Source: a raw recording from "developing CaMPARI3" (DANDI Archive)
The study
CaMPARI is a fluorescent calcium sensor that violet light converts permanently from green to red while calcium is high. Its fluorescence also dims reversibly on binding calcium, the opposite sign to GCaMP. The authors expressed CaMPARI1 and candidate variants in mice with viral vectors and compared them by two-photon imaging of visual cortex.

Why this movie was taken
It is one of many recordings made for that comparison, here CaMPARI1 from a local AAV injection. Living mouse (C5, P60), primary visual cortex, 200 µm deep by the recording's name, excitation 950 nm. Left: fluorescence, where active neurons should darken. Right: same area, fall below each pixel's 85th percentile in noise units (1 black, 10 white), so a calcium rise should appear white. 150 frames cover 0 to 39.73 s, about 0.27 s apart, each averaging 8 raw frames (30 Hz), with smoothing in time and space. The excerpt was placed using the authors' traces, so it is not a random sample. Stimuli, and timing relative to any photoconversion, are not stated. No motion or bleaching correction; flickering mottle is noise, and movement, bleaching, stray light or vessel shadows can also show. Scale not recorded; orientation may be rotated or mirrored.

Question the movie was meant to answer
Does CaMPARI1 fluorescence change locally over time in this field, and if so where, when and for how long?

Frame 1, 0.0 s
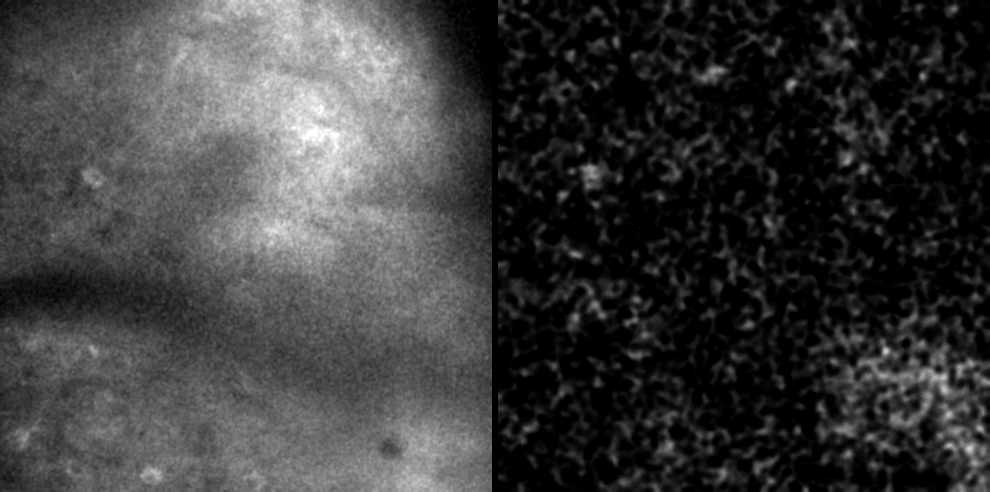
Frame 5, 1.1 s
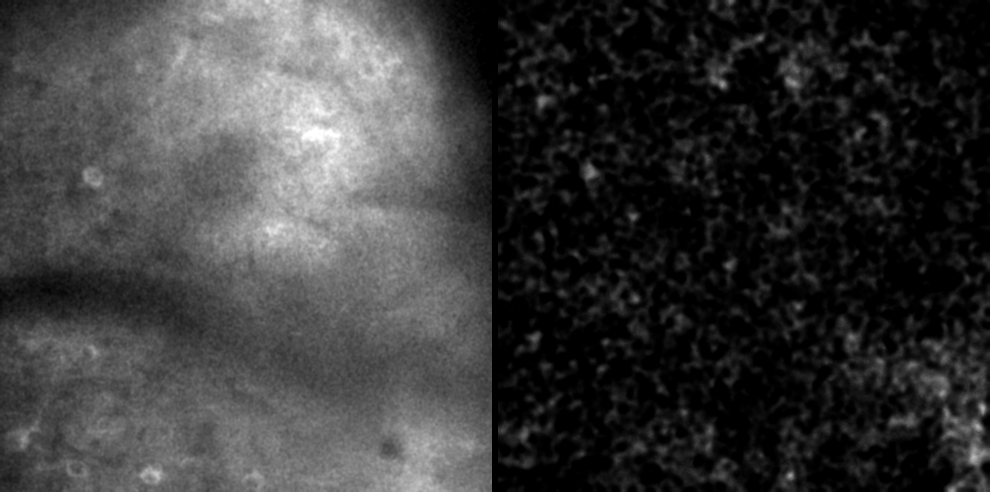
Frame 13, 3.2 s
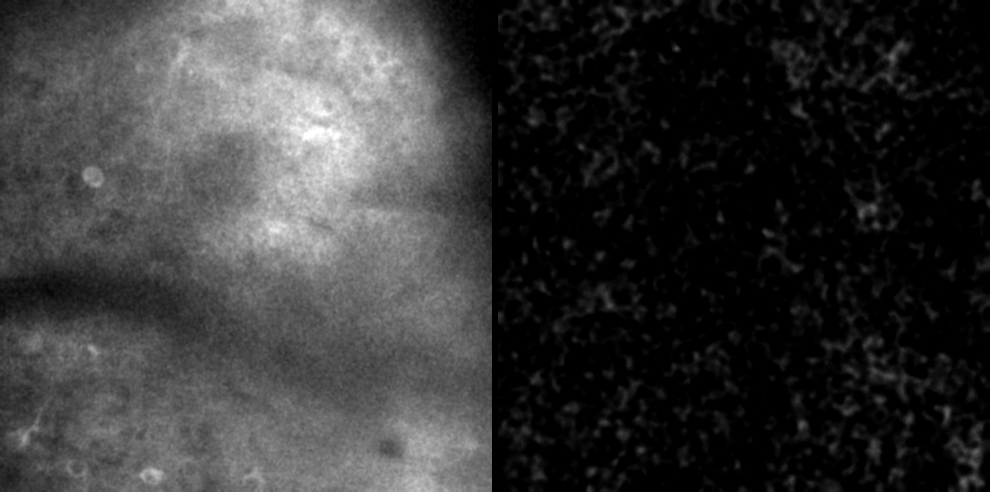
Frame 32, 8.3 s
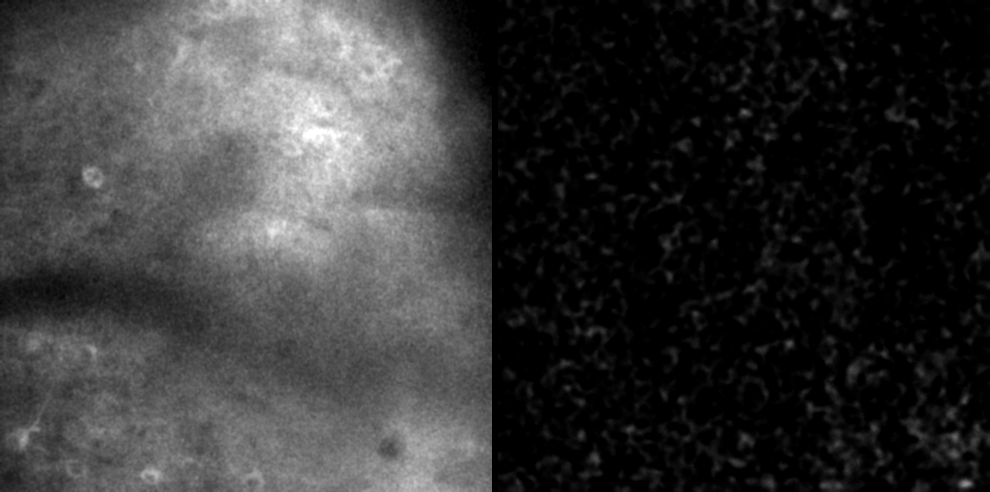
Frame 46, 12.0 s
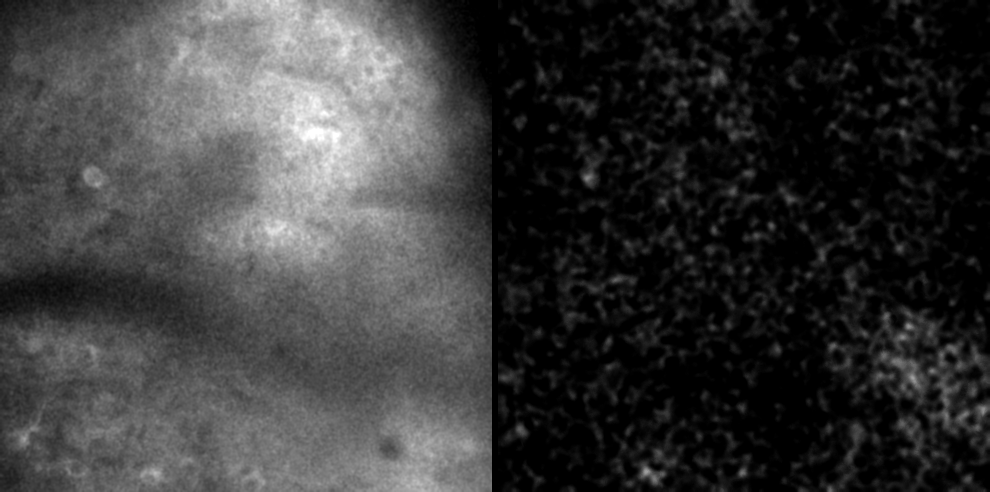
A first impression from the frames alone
Somatic dimming recurs every 11 to 13 s, as if a repeated drive were present. Seen: the isolated neuron is already dim at 0 s, then dims again from about 8, 19 and 32 s. The edge neuron joins from about 8.5 s and 19 s. Inferred: a repeated visual stimulus could pace this, but the stimulus is not stated. Slow arousal or vascular rhythms near 0.1 Hz are alternatives, and only about three cycles fit in the clip.

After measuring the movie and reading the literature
Neuron dimming follows a likely 12-second visual stimulus
Two mouse visual-cortex neurons dim about every 12 seconds in step with a clock shared by the whole-field signal of five other recordings, most likely because a visual stimulus was repeated on that schedule, though no stimulus record is available.

CaMPARI1 dims when calcium rises, so repeated darkening means repeated activity. The first reader saw an isolated neuron darken every 11 to 13 s, joined at the two middle cycles by a neuron at the lower edge, and wondered about a repeated stimulus. The dimming is confirmed; the cause is inferred, because there is no stimulus log, no stimulus-free control and no calcium-insensitive channel.

Relative to its surround the isolated neuron falls 6, 11 and 15% at 10.7, 21.1 and 34.4 s and is already 8% down at 0 s; the edge neuron falls 7.5 and 12% at 10.9 and 21.9 s. Noise is under 1% and lateral movement under 0.1 pixel. This is a few cells, not the field: of 15 somata checked, three show a drop above 5% in any predicted cycle. The surrounding tissue dims about 3%, and 6 to 8% over a vessel shadow.

Three cycles cannot separate a stimulus from the slow rhythms of an anaesthetised brain; indeed, within this clip alone 12-17% of arbitrary alignments do as well. Other recordings help, because each clip carries its position in its raw recording. A spontaneous rhythm would have arbitrary phase. Across six recordings from four mice the best common period is 12.04 s with similar phase throughout (none of 5000 random shifts as strong at 12 s; p = 0.0014 over all periods). Brightness fell in 18 of 19 predicted cycles; with one recording per mouse, p at 12 s stays at or below 0.0082. Of 17 cells with a strong 12 s component, 14 share the phase.

Some results disagree. rec_15977356 fits 8 s better and has no locked cell; rec_15977579, the one movie labelled as stimulated, has locked whole-field phase but no cell at that phase; two cells of rec_15977339 dip at another phase, and 321.3 s is not a whole number of 12 s cycles. The edge neuron has one extra shallow dip off schedule.

Published methods supply a likely cause: 4 s of drifting grating and 8 s of blank for CaMPARI2 in V1 (PMC6202339), and 4 s with 4 or 8 s of gray, in eight directions, for CaMPARI1 (PMC9871923). Direction tuning would explain the edge neuron's missing last response, but is untested. Evoked blood volume may add to the field-wide part, since gratings alter even GFP (PMC12119086).

The reader's guess is probably right (about 85%), and the finding is ordinary: visually evoked CaMPARI1 dimming is already reported (PMC9871923). What remains is only an unstated stimulus period recovered from the data.

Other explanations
1) Free-running slow cortical or arousal rhythm near 0.1 Hz: about 7%. For: similar period, field-wide dimming, no sharp alignment within this clip alone. Against: common phase in 18 of 19 cycles, four mice. 2) Vasomotion or blood absorption as sole cause of the somatic dips: about 3%. For: vessel shadow and patch dim 6-8%; gratings change even GFP fluorescence (PMC12119086). Against: two somata fall 11-15% below their own surround while many neighbours do not; crude vessel width was narrower, not wider, when the field was dim (r = +0.56 with brightness). A vascular share of the field-wide 3% is not excluded. 3) Screen light, laser or other instrument cycling at 12 s: about 4%. Against: dimming is cell-selective and two cells of rec_15977339 start to dip at 2.5-2.8 s of the cycle instead; but it could contribute to the field-wide signal. 4) Motion or focus: about 1%. Lateral shift at most 0.08 px; axial motion untested; the two neurons disagree in the third predicted cycle. An 8 s grating schedule is not supported by pooled data (p = 0.49 onsets, 0.69 field) but is preferred by rec_15977356.

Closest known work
PMC9871923 (opened, passages): nearest. CaMPARI1, V1, AAV, 950 nm, 30 Hz, 4 s gratings with 4 or 8 s gray; reports fluorescence decreases during the stimulus in some cells. Different mice and averaged statistics. PMC6202339 (opened, passages): CaMPARI2, V1, 950 nm, 4 s grating and 8 s blank, matching 12.04 s; different sensor. PMC12119086 (opened, passages): GFP changes with gratings and vessel dilation. PMC12285523 (abstract only): anaesthetised vascular oscillations near 0.1 Hz. Left as new: nothing biological; only the recovery of an unstated 12 s period for these files.

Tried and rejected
First hypothesised an 8 s schedule, since 321.3 s fits 40 trials; pooled folding failed. Spectra from this clip alone (10.6-12.8 s) cannot separate stimulus from a 0.1 Hz rhythm. Phase agreement at 6 and 15 s was discounted: 7% and 16% of variance against 50% at 12 s. Cell-onset clustering is weaker than the field test (p = 0.006 at 12 s, 0.027 over periods). With linear detrending, the one-per-mouse scan using the main movie and rec_15977338 misses significance (p = 0.066). Excerpting and processing: averaging 8 frames and 0.4 s smoothing are far shorter than 12 s; 40 s clips with drift removal can favour periods near 12 s, and clips were chosen for a dip, but neither can set phase on the absolute recording clock, which the random-shift null tests. Excerpting does mean response rates cannot be generalised.

